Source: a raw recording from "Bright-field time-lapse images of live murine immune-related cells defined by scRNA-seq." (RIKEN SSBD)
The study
The depositors filmed single live mouse cells in bright field, then isolated each with an automated cell picker and assigned its type by single-cell RNA sequencing. One set covers three cell lines (T cell, leukemia, hematopoietic progenitor); the other covers primary blood CD4+ T, CD8+ T and B cells.

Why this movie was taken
It is one of many recordings in a collection pairing label-free movies with sequencing-defined cell types, and was not chosen for any event. It shows one cell typed as the leukemia line, apparently imaged in a mixture of the three lines (inferred from the file name). Single greyscale panel, transmitted light, one focal plane, 20x objective; brightness is optical contrast and depends on focus, not a reporter. 30 frames, 1 min apart, 0 to 29 min. The field is 32 x 32 µm, enlarged 4x to 0.08 µm per pixel, with fixed contrast and no frames dropped or averaged. The crop appears re-centred on the cell in each frame, so travel across the dish cannot be read. No treatment or control is recorded; medium, temperature and substrate are unknown.

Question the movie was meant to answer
No specific question is stated; what do this cell's shape, outline and internal texture look like over 29 min, and do they change?

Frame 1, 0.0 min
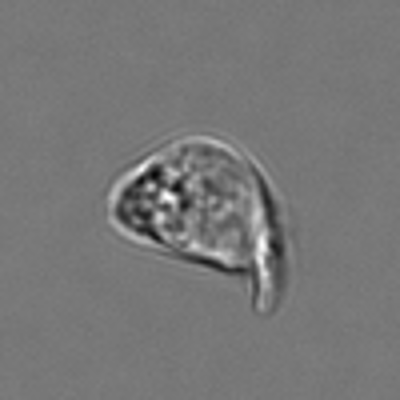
This is a single living mouse leukemia cell, a blood cell line identified by sequencing after filming. Such cells carry a large nucleus in a thin layer of cytoplasm, bounded by a membrane lying over a contractile actin-myosin cortex. Cortical tension tends to round the cell, while local actin polymerisation pushes out sheets, ridges or blebs, so outline reports the balance between them. With no label or recorded treatment, the movie tests how this balance and the internal organisation behave unprovoked over 29 min.

The cell is already polarised rather than round. Its body, about 14 by 11 µm, tapers to a blunt end packed with strongly refractile granules, probably mitochondria, lysosomes, other vesicles or lipid droplets. The smoother, finely mottled region filling the wider part is probably the nucleus, which would have crowded the organelles to one side. Opposite the granules, the cell extends a slender, finger-like projection about 2 µm wide and 4 µm beyond the body, continuous with a ridge along its flank; this may be a membrane sheet seen edge-on. In crawling leukocytes, organelles often trail behind the nucleus, which would make the projection side the front. However, a retracting tail is also possible, and one frame cannot decide. The continuous, sharp outline gives no sign of lysis.

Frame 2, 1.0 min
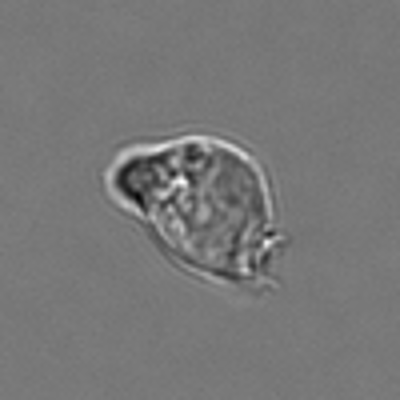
The cell is remodelling its surface at both ends within a minute, which shows an active, fast-turning-over cortex. The 4 µm finger and its flank ridge are gone, and in their place the cell carries short, irregular folds reaching only 1-2 µm from the same side. This suits a thin, actin-driven sheet that collapsed or folded and is now ruffling, better than a stiff tail being slowly withdrawn. However, part of it could have swung out of the focal plane.

At the opposite end, the blunt taper has become a rounded knob about 5 µm wide, with the outline dipping inward on both sides behind it. Probably myosin-driven cortical contraction is narrowing this neck, as in the uropod of crawling leukocytes. The refractile organelles now lie more around the neck and along the presumed nucleus, leaving the knob's tip smoother. Ruffles opposite a knob favour the ruffled side as front, but a bleb-like protrusion at the knob would look similar.

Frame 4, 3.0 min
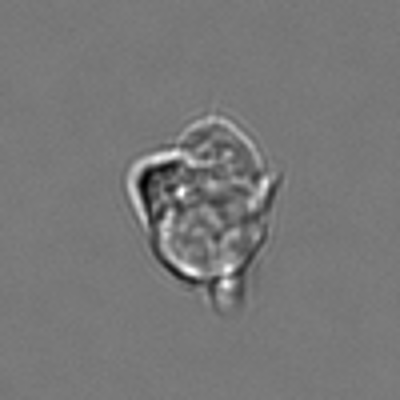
The cell is breaking its single axis and protruding from several places, so its cortex is probably being loosened and rebuilt locally rather than driving steady front-to-back crawling. By 2 min the pinched neck has opened into a broad, smooth edge, and folded ruffles reach about 4 µm from the opposite side, displaced along the margin from where they stood a minute earlier. By 3 min a rounded lobe about 7 µm wide and 4 µm tall bulges near that site, a blunt stub about 3 µm long projects from the far end, and a thin fold lies along the flank between them.

The lobe's smooth arc suggests pressure-driven, bleb-like expansion, and the line across its base could be the older cortex. However, its mottled contents mean cytoplasm has already entered, so an actin-filled lobe or overlapping fold remains possible. The uropod reading at 1 min now looks weaker: the knob has become a blunt corner without a neck. Rolling of a loosely attached cell could also have shifted these structures.

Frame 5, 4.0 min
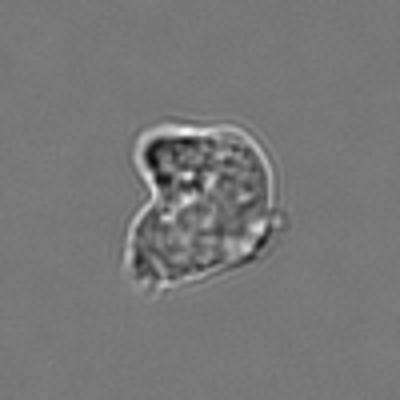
The cell is absorbing its 3 min lobe into the body while pushing out margin elsewhere, so protrusion continues to relocate rather than settle into one front. The lobe's outline now runs smoothly into the neighbouring blunt corner, the line across its base has disappeared, and granular cytoplasm reaches its edge. This fits a bleb whose old cortex has been dismantled and whose membrane has gained a new one, though a flattened or unfolded sheet would look similar.

At the far end, the stub is gone and a broad, thin-edged corner with an internal fold now extends beside its former site, probably a sheet spreading or the stub folding down. Between this corner and the blunt one, the flank dips inward about 2 µm. Local myosin contraction could cause that, as could bulging on either side of a stationary margin. Refractile organelles cluster beside the dip, near the presumed nucleus. The flank fold has shrunk to a small tag, but rolling or a focus shift could contribute.

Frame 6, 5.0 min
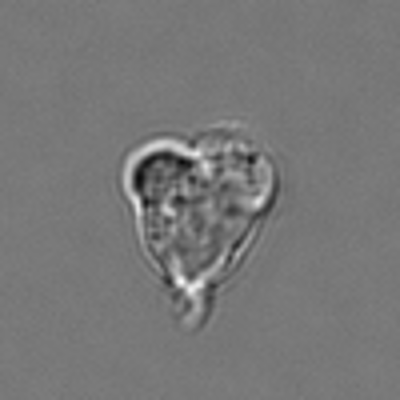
The cell has regathered its outline into a single axis, so its polarity is being repeatedly lost and rebuilt. The broad, folded corner seen at 4 min has probably narrowed into a projection about 4 µm long and 2-3 µm wide. Thin membrane edges run from this projection up both flanks, standing about 1 µm clear of the body on one side. That arrangement suggests an actin-rich sheet wrapping the tapered end and gathering at its tip, rather than a plain tail full of cytoplasm.

Opposite it, a cleft divides the margin into a smooth lobe and a granular one. The granular lobe has a faint outer rim 1-2 µm beyond its contents, probably a new bleb or thin sheet. The flank dip has nearly flattened, so any contraction there was brief. The smoother presumed nuclear region faces the projection, as at 0 min. Measured against the background texture shared between frames, the cell has shifted only about 3 µm toward the projection side in five minutes, including a step back of about 1 µm in this last one. It is therefore exploring its surroundings rather than crawling steadily, and rolling could explain part of the rearrangement.

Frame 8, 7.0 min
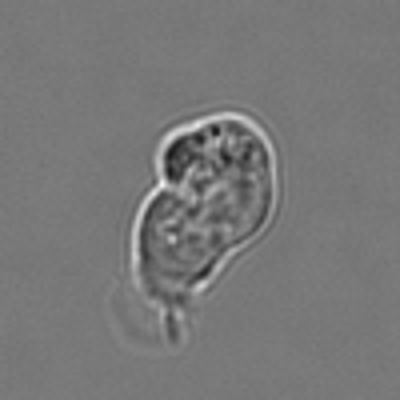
The cell begins to move as a whole toward its projection end, while the large lobe behind it fills and is taken back within two minutes. The faint-rimmed granular lobe had grown by 6 min into a thin-edged bulge about 4 µm tall and 6 µm wide, with granules reaching its tip. That supports a pressure-driven bleb carrying organelles with it, though actin could also push it; blebs of other cells retract over about 1-2 min as a new cortex forms and contracts (PMC4632591). By 7 min the bulge has merged into a broad, smooth end.

That smooth end has drawn in by about 3 µm and the projection's tip has advanced about 4 µm, carrying the cell's centre some 3.5 µm in one minute relative to the background texture; for the previous six minutes its net shift was only about 2.5 µm. The projection end is therefore leading, as suggested at 0 and 1 min, despite the lobe's size. There, the projection broke into short folds at 6 min, and a stalk about 3 µm long stands at 7 min. Beside it, a very faint arc bounds what may be a thin leading veil or an out-of-focus bleb. The cleft between the lobes has opened out, while a notch below the smooth lobe has deepened, perhaps through local contraction. Passive drift remains possible.

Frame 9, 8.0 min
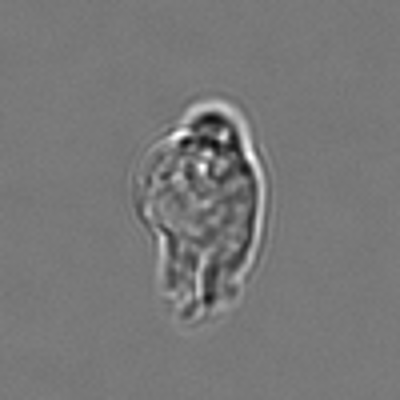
The cell is now crawling, or being carried, with its pleated end in front and a compact knob behind: its centre advances about 5 µm in one minute relative to the background texture. Both ends move by some 4-5 µm, so the cell translates at nearly constant length, about 19 µm, rather than merely stretching. This is the polarity sketched at 1 min, a knob opposite a ruffled end, now coupled to travel. The broad, smooth end has narrowed to a cap about 4-5 µm wide, with strongly refractile organelles gathered at its base. Cortical contraction at the rear probably squeezed this end and helped push the contents forward.

At the leading end, the single stalk has given way to a skirt about 7 µm wide with lengthwise folds some 5 µm long, probably an actin-supported membrane sheet thrown into pleats. The faint veil beside the stalk may have folded into it. Meanwhile the deep flank notch has been replaced by a shallow, thin-edged bulge containing granules, which suggests cytoplasm filling a bleb or flattened lobe. Rolling alone would not explain so large and directed a shift with the axis kept, though passive displacement cannot be excluded.

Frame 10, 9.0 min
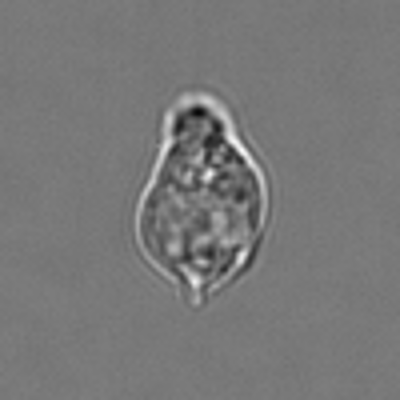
The cell makes its longest step of the sequence so far, about 8 µm in a minute toward its ruffled end, and arrives as a smooth pear with the knob trailing. Its rear advances about 8 µm and its front nearly 7 µm, so the body has caught up with its leading sheet while the whole cell moved. The pleated skirt has shrunk to a stub about 2 µm long, plus a thin fold along the neighbouring margin; its actin probably disassembled or the sheet folded beneath the cell. The granule-filled flank bulge has merged into a continuous, smooth edge, as expected if a bleb regained its cortex.

The knob, still about 5 µm wide, stands on shoulders that slope inward on both sides. Its persistence and trailing position support the uropod reading from 1 min. Refractile organelles fill the shoulders, while the mottled, presumed nucleus occupies the wide part toward the front. That matches moving leukocytes, which often carry the nucleus forward (PMC12307229) and gather lysosomes at the uropod (PMC8184920). A barely detectable streak now extends behind the knob over ground the cell has just left, perhaps a first retraction fibre. Passive carriage remains possible, but shape, organelle layout and direction agree with crawling.

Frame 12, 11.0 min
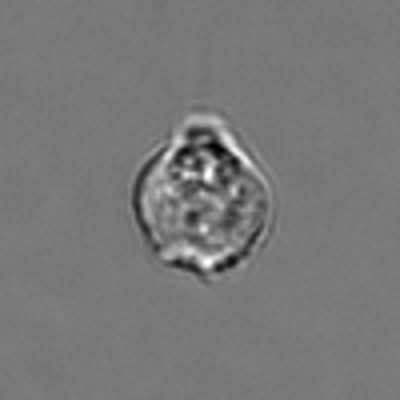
The cell stops travelling and rounds up. After the 8 µm step at 9 min its centre moves less than 0.5 µm in the next minute and then slips back about 1 µm, while its length falls from about 17 to 13-14 µm at a width near 11 µm. Between 10 and 11 min most of this shortening comes from the ruffled front drawing back, so cortical tension probably now outweighs protrusion while the rear stays put. Since volume should change little this quickly, the smaller outline suggests a taller or tipped cell. The margin's contrast has reversed along one flank and the ruffled end, which fits edges now lying at a different height, though refocusing would do the same.

The knob shrinks first, drawn down by 10 min to a low cap as the shoulder beside it swells, so some of its cytoplasm probably flowed into the body. It survives at 11 min as a stub about 4 µm wide, with refractile organelles packed at its base. Behind it, a faint streak over the path just travelled is now distinct, as a retraction fibre left by a crawling cell would be. It may be holding the rear. The opposite end still carries folds at 10 min, then retracts to a puckered margin. Axis and organelle position therefore outlast most protrusions.

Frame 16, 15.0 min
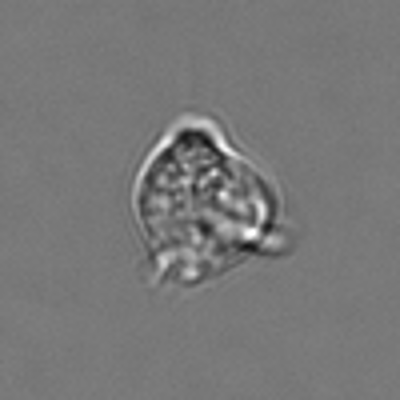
The cell has ended its brief rounding and resumed protruding, almost entirely from the end opposite the cap, but it no longer goes anywhere: its centre stays within about 1 µm for four minutes. By 12 min a pleated skirt about 4 µm long pushes out, while a smooth lobe swells along one flank. The skirt is replaced by a knobbly tuft at one corner at 13 min, then by crumpled folds back on the axis at 14 min. At 15 min a thin spike and a blunt stub flank a broad, thin edge. Repeated actin-driven extension and collapse probably causes this, with no protrusion stabilised into an advancing front.

The cap keeps its 4-5 µm smooth outline and orientation throughout, which argues against tumbling, though rotation about its axis remains possible. The faint streak beyond it stays on one line of the background while the body swings about it, so it is more likely a real strand than an optical edge. It lies over the path travelled at 7-9 min, as expected of a retraction fibre, and an anchored uropod could explain why protrusion fails to move the cell. The refractile organelles are no longer clustered at the cap's base but more spread through the body, which weakens the 11 min claim of stable organelle position.

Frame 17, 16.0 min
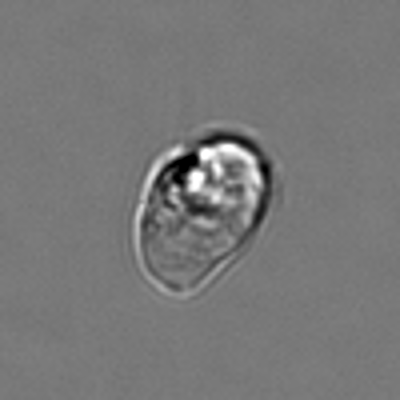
The cell withdraws its ragged front and slips about 2.4 µm backward, toward the streak and away from its former front, within a minute. The spike, stub and thin edge are gone; in their place a rounded end about 7 µm wide holds some 4-5 µm of fine, granule-poor texture. Because this end lies about 2 µm behind the margin of 15 min, it is better read as a smooth front left by retraction than as a newly advanced lobe. The clear texture may be cytoplasm from which organelles were excluded, or the nucleus shifted into that end.

Opposite it, the cap has disappeared and a sharp cleft cuts the margin near its former site. The faint streak persists on its old line and meets the cell close to this cleft, so the cleft may mark where the fibre pulls on the cortex while the body bulges past it. Strongly refractile organelles cluster around the cleft and in the neighbouring lobe, whose reversed edge contrast suggests that it stands taller or at another focal height. Elastic recoil along a tether would suit the backward shift. The kept attachment line makes whole-cell tumbling unlikely, although tilting or rotation about the streak could still produce much of this change.

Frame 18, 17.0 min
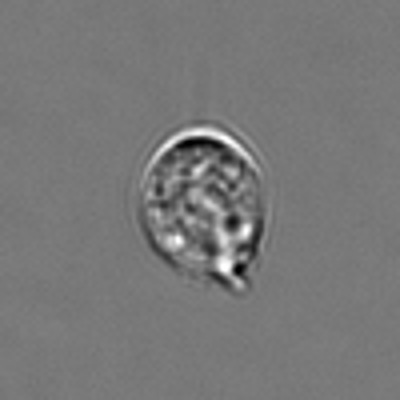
The cell rounds up again within a minute, its body shrinking to about 11-12 µm at a width near 10 µm, with only a pointed stub about 2 µm long left outside it. Cortical tension probably pulled the clear end back and closed the cleft, as in the rounding at 11 min. This is the smallest outline so far, which implies a taller or tilted cell. Its centre returns about 2 µm toward the front, undoing most of the slip at 16 min.

Strongly refractile organelles now sit at the base of the stub, near where the clear end had been, while a smooth, taut arc covers the former cleft end. The faint streak still lies on the same line and points at the middle of this arc, so the tethered end has stayed where it was and the cell has probably not turned over. Tilting, rotation about the tether, or a change in which organelles are in focus can account for the altered interior better than transport of so much material in a minute. Coarse mottling fills the rest of the body, so the nucleus can no longer be picked out. The granule-poor zone at 16 min was therefore a transient arrangement or view.

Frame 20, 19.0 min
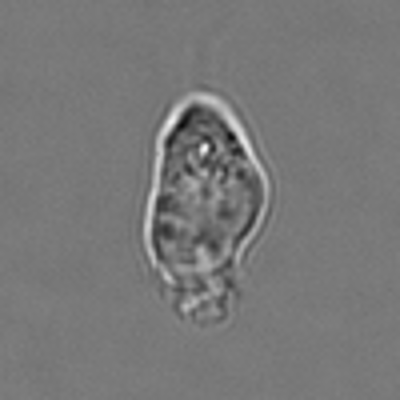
The cell ends its second rounding and rebuilds a single long axis, lengthening from about 13 µm including the stub to 16 and then 18-19 µm while staying near 10 µm wide. Most of this gain comes from the protruding end, whose margin moves out about 4 µm while the tapered end stays within about 1 µm of its place. More outline at similar width suggests the cell is flattening, or tipping back into the plane, as cortical tension relaxes or becomes concentrated at one end. The smooth arc tapers to a blunt cone by 18 min, probably by cortical contraction. Opposite it, the stub becomes a sharp spike, then a crumpled tuft about 5 µm wide and 4 µm long, as expected of an actin-driven sheet gathering and reopening.

Refractile granules now favour the tapered half, while the smoother region behind the tuft is probably the nucleus, restoring the 0 and 9 min layout. The streak beyond the taper shows as a pair of faint edges, most distinct so far at 18 min, still on the line it has held since 9 min. The cell thus stretches from a held rear rather than crawling, which fits a retraction fibre acting as a tether.

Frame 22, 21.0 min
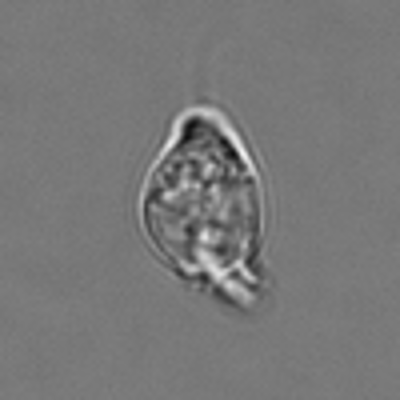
The cell keeps the axis it rebuilt at 18-19 min while reworking the protrusions at one end, so its polarity now outlasts any single fold of membrane. By 20 min the crumpled tuft has opened into a fan of separate ridges up to about 4 µm long. A minute later these have given way to one stout ridge, reaching roughly 3 µm beyond the margin, and a shorter one beside it, both slanted toward one flank. The main ridge continues across the body's edge, which suggests a sheet gathered into a fold over or under the cell. Probably actin support collapsed on one side and persisted on the other.

The opposite end narrows to a cone, then a cap about 4 µm wide with a slight neck, as local cortical contraction would produce. Granules lie behind the cap, and the faint streak still extends beyond it, bending near its far end as a slack strand might. The cell's centre moves by less than 0.5 µm over these two minutes, so the ruffling produces no travel. An anchored rear would explain this, though poor adhesion at the front would also leave the cell in place.

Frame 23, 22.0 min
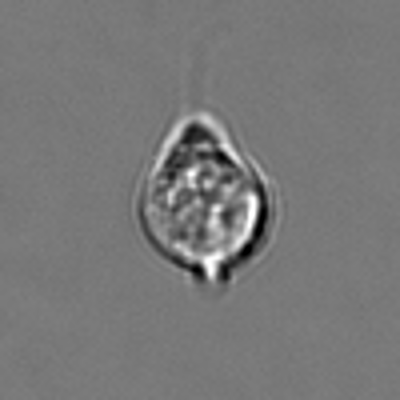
The cell retracts its protruding end for a third time, but keeps its opposite taper, so contraction now reshapes it without erasing polarity. The two slanted ridges have collapsed within a minute into one stub about 1-1.5 µm long on the cell's axis, and the body behind it has become a taut, nearly circular arc. Probably actin support for the folds was lost and cortical tension drew the membrane in. Overall length falls from about 16 to 14 µm at a width near 10 µm, and edge contrast strengthens and reverses along one flank, suggesting a taller cell, though refocusing could contribute.

The cap has lost its slight neck and become a plain cone. Paired faint streaks about 2 µm apart extend some 5 µm or more beyond it, more distinctly than at 21 min. They flank a darker core, so they are probably the edges of one out-of-focus strand rather than separate retraction fibres. The strand has kept nearly the same line through three retractions, a backward slip and repeated swings of the body, which makes an optical artefact of the cell's edge unlikely. Its alignment with the retained cone supports anchorage. Coarse mottling again hides the nucleus.

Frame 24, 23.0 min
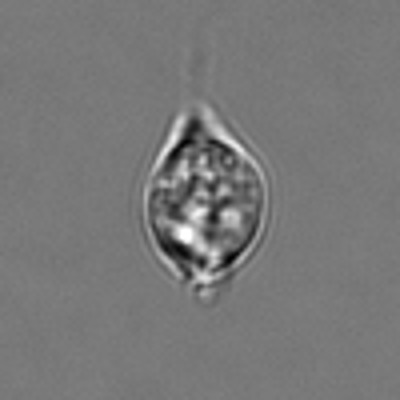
The cell ends its brief retraction and becomes spindle-shaped, its taper now drawn out as if under tension. Its centre moves about 1.6 µm away from the streak as this happens, so the body appears to be pulling against a held rear. The cone's sides have turned concave within a minute and narrow to about 2 µm, where they run into the paired faint streaks without a closed tip. This strengthens the 22 min suggestion that the streaks edge a single tether, probably leaving the focal plane. Granules stop at a rounded boundary short of the cone's tip, so the neck probably holds mainly cortex and little organelle-bearing cytoplasm.

At the opposite end, the taut arc has tapered, and the stub now carries a bead about 1.5 µm wide, perhaps a small bleb or a gathered remnant of membrane. Overall length rises from about 14 to 16 µm at unchanged width. The flank's heavy, reversed edge contrast has disappeared, suggesting a flatter cell, although refocusing could explain this and the newly refractile patch near the stub. A tethered rear fits best, and the step is too small to count as renewed crawling.

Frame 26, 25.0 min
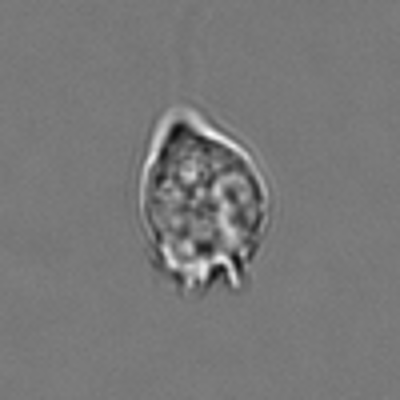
The cell pushes out its ruffled end and then recoils, so the spindle shape of 23 min was brief. By 24 min the beaded stub has been replaced by a slanted fold ending in a spike, with a very faint veil beside it; the cell reaches about 18 µm and its centre has moved another 2 µm away from the streak. This suits an actin-supported sheet spreading with one pleat in focus. A minute later the cell has drawn back to short spikes and an arched fold along a margin about 7 µm wide, its length to about 14-15 µm, and its centre slips back by more than 1 µm.

The taper loses its concave sides by 24 min and ends at 25 min in a closed, blunt tip skewed toward one flank. The streak remains beyond it, somewhat fainter than at 23 min and still reaching toward the tip. Advance followed by partial return along the same line is what an elastic tether would give, although contraction of the front alone could also draw the centre back. A curved internal band on the opposite flank may be a surface fold or organelles around a nuclear edge. Polarity persists without net crawling.

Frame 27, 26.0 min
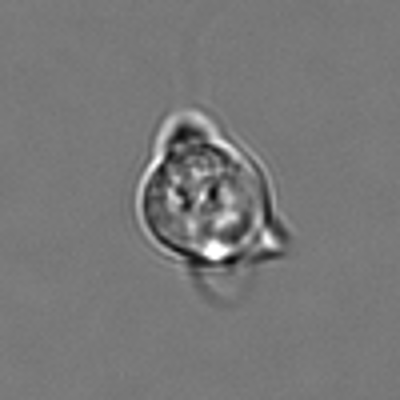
The cell retracts its ruffled end for a fourth time and rounds its main body, while rebuilding the cap opposite. The spikes and arched fold have gone within a minute, leaving a taut arc and a pointed tuft about 2 µm long displaced to one flank. Probably most folds lost actin support and cortical tension drew them in. Along that flank the outer margin stands up to about 1 µm clear of an inner edge and runs into the tuft, which suggests a thin sheet gathered there.

Beyond the arc, a very faint curved edge about 5 µm wide and 3 µm tall resembles the veil at 7 and 24 min. It may be an out-of-focus sheet or a low-contrast bleb, so retraction is probably incomplete.

The skewed tip has become a rounded cap about 4-5 µm wide with a slight neck, probably through renewed contraction at its base, so the taper's relaxation was temporary. The curved internal band at 25 min has vanished, making it a poor guide to the nuclear edge.

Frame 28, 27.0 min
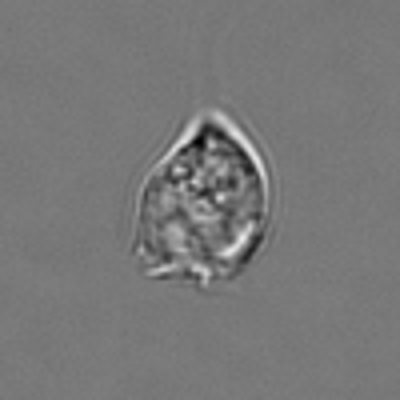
The cell ends its fourth retraction and spreads its ruffled end again, so the cycle of contraction and protrusion continues on the same axis. The taut arc has opened within a minute into a blunt, ragged margin about 8 µm wide, with folds lying along it and reaching only about 1 µm out. Probably actin is rebuilding a sheet there. The faint veil has gone, having perhaps filled with cytoplasm, folded into this edge or left focus.

The flank tuft is also lost. A curved ridge now lies just inside the margin near its former site, perhaps the gathered sheet drawn back against the body. The body shifts about 2 µm sideways, away from that flank, but gains almost nothing along its axis.

Opposite, the cap and its neck have merged into a smooth cone, as if contraction at the neck relaxed and cytoplasm redistributed. The edge contrast has softened along the other flank, which suggests a flatter cell, though refocusing could contribute. Granules favour the cone half, as at 19 min. The streak beyond the tip is fainter and curved but still present, so the tether has probably slackened or moved further from focus rather than been lost.

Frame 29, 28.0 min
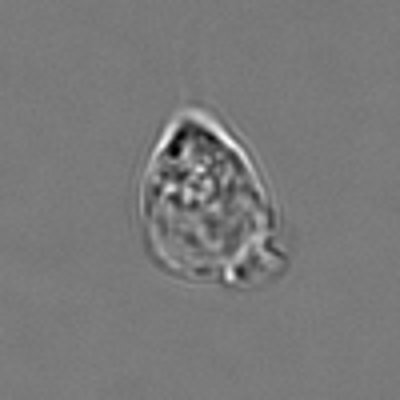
The cell concentrates its protrusion into one corner and smooths the rest of its ruffled end, so the spreading begun at 27 min narrowed rather than continuing across the margin. Within a minute the 8 µm ragged edge has become a mostly smooth arc, while a folded fan about 4 µm wide and 3 µm long stands to one flank. Probably actin support persisted or restarted only there, while cortical tension drew in the rest. The fan rises where the curved ridge lay at 27 min, so that ridge may have been the fold from which it opened. Its thin, pleated outline favours a sheet over a bleb.

The opposite cone stays closed and smooth, though its tip is now skewed away from the fan, and the body shifts about 1.6 µm toward the fan, so the axis tilts without reversing. Slight rotation could contribute. Refractile organelles gather more distinctly in the cone half, and the finer-textured region filling the rounded half is probably the nucleus, strengthening the layout seen at 19 min. A faint streak still extends beyond the tip, so the rear is probably still tethered while the body swings.

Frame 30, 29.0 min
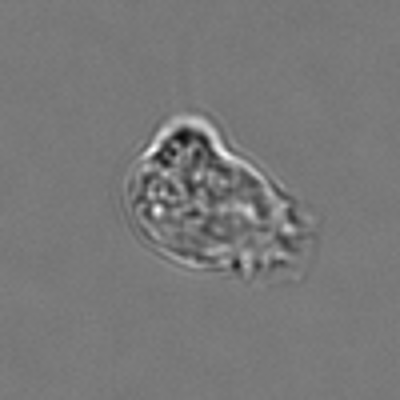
The cell builds on its single protruding corner and bends its body toward it, so the protruding end has steered sideways without a new axis forming from scratch. Within a minute the folded fan has widened from about 4 to 6-7 µm, and its ridges now diverge toward a very faint outer edge some 3-4 µm beyond the granular body. That thin rim between ridges strengthens the reading of one pleated sheet, probably spread by renewed actin polymerisation.

The skewed cone has rounded into a cap about 5-6 µm wide, with the outline dipping inward at its base, most clearly on the fan side. Contraction there probably reshaped it, as at 26 min. The cap keeps its orientation while the body swings toward the fan and bulges on the opposite flank, which suits bending better than simple rotation.

Refractile organelles fill the cap and this bulge; the nuclear region is less distinct. The cell ends only about 2-3 µm from where it stopped at 9 min, most of that sideways toward the fan, after 20 min of active protrusion. A faint streak still runs from the cap, so an anchored rear remains the likeliest reason, though weak adhesion at the front is not excluded. The outline is continuous and without signs of lysis.

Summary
The leukemia cell probably shapes and moves itself through a contest between cortical tension, which rounds it, and local actin or pressure, which pushes membrane out. Over 0-6 min it moved protrusions around its margin, growing and reabsorbing granule-filled lobes, with little net travel. Between 6 and 9 min it moved about 16 µm toward its ruffled end, by about 3.5, 5 and 8 µm per minute, while elongating and then trailing a knob packed with organelles. It stopped abruptly, rounded by 11 min, and left a faint streak behind the knob over the ground it had crossed. For the next 20 min it ended only 2-3 µm from that place. A cap or cone stayed at the streak's end while folds opened and collapsed opposite. At 16 min it slipped about 2 µm backward and its front became smooth, and at 17 min it rounded; the streak kept its line. It pulled nearly 4 µm away from the streak over 22-24 min and then partly recoiled. By 29 min a pleated sheet had spread at one corner and the body bent toward it. The outline stayed continuous throughout.

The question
The movie largely answers it for outline. Shape clearly changes, often within a minute: tapered with a projection (0 min), lobed (7 min), pear-shaped (9 min), smooth-ended (16 min), spindle-like (23 min), and capped with a spreading sheet (29 min). Although the view follows the cell, the background texture shared between frames shows travel: a fast run, then arrest. That run could still include passive carriage, or a shift of the stage if the texture belongs to the optics; the matching polarity and the streak along the path favour crawling. Internal texture also changes, from organelles crowded at one end with a smoother presumed nucleus (0 min), through strong clustering (16 min), to coarse mottling (17 and 22 min) and wider scatter (29 min). Its meaning is less clear, because focus, cell height and rotation alter refractility and nothing marks the nucleus. The frames cannot show the cause of arrest, and one untreated cell cannot define its type.

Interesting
1. The cell ran about 16 µm in 3 min and then stalled, with a streak joining its rear to the path from 9 min onward. The streak kept nearly the same line until 23 min, then bent and faded without clearly disappearing. This suggests a retraction fibre, of the kind left by other migrating cells (PMC9786993), that failed to release and held the cell. Confidence is high for the displacement relative to the background, moderate that the streak is a cell-derived strand, and low to moderate that it caused the arrest. Cutting the strand with a laser, or filming with a membrane dye on adhesive and non-adhesive surfaces, would test this.

2. Retractions near 11, 17, 22 and 26 min, all after the arrest, suggest a recurring contraction-protrusion cycle, perhaps from oscillating myosin activity. Confidence is high that retractions recur and low that they are rhythmic, with four events sampled each minute. Filming many cells every few seconds with actin and myosin reporters, with and without a myosin inhibitor, would test this.

3. Faint veils at 7, 24 and 26 min and the rim between ridges at 29 min suggest that the folds are parts of thin sheets. Confidence is moderate at 29 min and low earlier, when blebs could look similar. Three-dimensional imaging of membrane and actin, with Arp2/3 inhibition, would separate them.

